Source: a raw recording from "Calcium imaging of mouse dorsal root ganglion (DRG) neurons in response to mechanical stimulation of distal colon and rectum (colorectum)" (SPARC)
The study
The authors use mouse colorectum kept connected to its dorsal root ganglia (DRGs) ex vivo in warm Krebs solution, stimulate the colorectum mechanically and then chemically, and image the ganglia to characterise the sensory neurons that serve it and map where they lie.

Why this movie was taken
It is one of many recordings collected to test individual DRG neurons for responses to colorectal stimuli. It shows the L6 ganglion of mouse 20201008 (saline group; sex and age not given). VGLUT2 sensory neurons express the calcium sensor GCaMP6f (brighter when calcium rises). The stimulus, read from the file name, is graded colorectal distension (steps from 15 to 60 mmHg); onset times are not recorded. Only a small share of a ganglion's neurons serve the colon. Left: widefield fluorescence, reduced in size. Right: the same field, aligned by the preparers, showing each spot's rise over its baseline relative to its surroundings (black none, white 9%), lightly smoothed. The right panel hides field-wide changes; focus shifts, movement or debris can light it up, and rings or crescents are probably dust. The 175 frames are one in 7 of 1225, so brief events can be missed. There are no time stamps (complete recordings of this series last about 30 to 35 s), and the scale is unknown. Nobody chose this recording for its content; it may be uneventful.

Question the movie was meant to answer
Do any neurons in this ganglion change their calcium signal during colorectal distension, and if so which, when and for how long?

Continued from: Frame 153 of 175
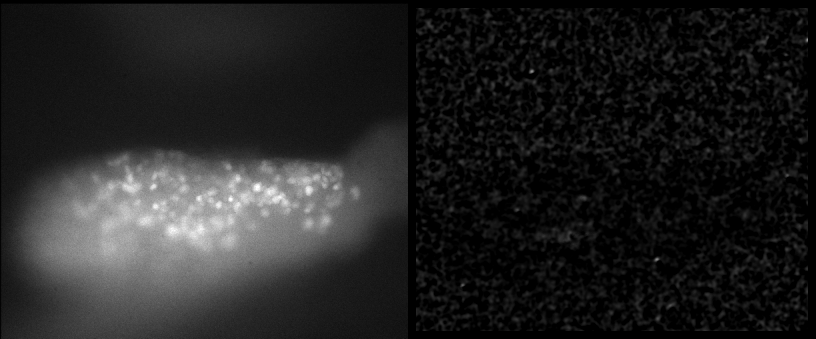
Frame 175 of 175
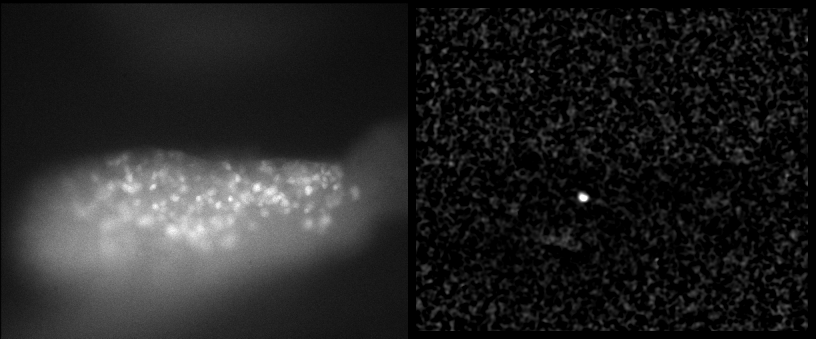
The neuron in the middle of the packed somata is firing again, so its near-silence at frame 153 was only a brief lull. Its calcium is lowest, but not fully cleared, at 153 to 154, makes a small rise to about half the map's ceiling at 156, and falls back by 158 to 159. It then climbs to the ceiling by 163 to 164, about a second at the usual recording length. It continues to rise beneath the map's limit, to about a quarter above rest near 174, as expected if sparse spikes give way to a faster train. The third and fourth episodes are probably one long bout with a lull.

The ganglion stays close to its resting position throughout, with only a faint patch and no shift before the rise. Movement therefore cannot explain this signal, and this bout is not tied to any visible pull on the ganglion.

Overall, this ganglion contains one convincing, repeatedly active neuron and one probable weaker cell toward the broad end, now quiet. The first two bursts began within about half a second of a held displacement, and the second stopped when it was released, as a stretch-sensitive colonic afferent would do. The late firing at rest shows that it also discharges without such a pull, through after-discharge, hidden gut tension or spontaneous activity.

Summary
In the L6 ganglion, sensory somata report spikes from their peripheral endings: spikes open voltage-gated calcium channels and GCaMP6f brightens. Gut stretch is known to trigger such spikes in colonic afferents. Here almost all VGLUT2 neurons stay quiet. One soma in the middle of the packed cells, the same each time, raises its calcium in frames 25–37, 45–71, 112–153 and 155 to the end. At about 0.2 s per frame, these last about 2.5, 5, 8 and at least 4 s; the last two are probably one bout with a lull near 153. A weak rise also occurs at 96–98. Calcium falls within about a second when firing stops, so the long plateaus imply continued spiking. A probable second neuron, toward the broad end, is raised from about 46 to 104, with a dip near 93–95. The ganglion is also held slightly displaced four times, at about 22–37, 43–64, 86–97 and 106–130, most strongly the last time. The patch along the lower somata is refocusing linked to these shifts, not firing.

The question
The movie answers this partly. One neuron in the middle of the packed somata convincingly changes its calcium, at or near the map's 9% ceiling in frames 28–34, 47–66, 114–117, around 125–138 and 163–175. A weaker cell toward the broad end is a probable responder, strongest at 51, 65 and 76, but refocusing could contribute. The patch at 44, 87 and 107 should not be counted.

The displacements probably mark the distension steps. Two other distension recordings of this ganglion show four holds of about 24 frames, each larger than the last, and an earlier study of this kind of preparation used four 5-s steps of 15, 30, 45 and 60 mmHg (PMC6513768); that match supports about 0.2 s per frame. Here the first and third holds begin late, so the pressure of each is uncertain. The neuron starts about half a second after the first two, stops on release of the second, barely responds to the third, starts about a second into the fourth and fires on after it. It is therefore probably, not certainly, distension-sensitive, and no threshold can be given. Small responses could be hidden by haze, dark bands or frame skipping.

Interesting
1. The mid-ganglion neuron's firing is time-related to the held displacements, and a soma at the matching place in another recording of this ganglion also brightens during each of the four, though it rises before the second. This suggests a stretch afferent with some ongoing discharge. I am moderately confident; a synchronised pressure trace, steps in random order and unstimulated controls would test it.

2. After the largest displacement ends, the neuron keeps firing. It slows to separate small transients about a second apart around 144, 149 and 156, then fires strongly again with the ganglion at rest. I am confident of the timing, not the cause: after-discharge, hidden gut tension or spontaneous bursting would all fit. Recording spikes from this cell during and after a known step, at full frame rate, would separate them.

3. The two cells differ: the broad-end neuron stays raised after the second release and through the third hold, yet is silent in the fourth and strongest, which is odd for a stretch sensor. It may serve another stimulus or organ, or have left focus. Confidence is low. Local probing of the colon, retrograde tracing from it and focus-stabilised imaging could decide.

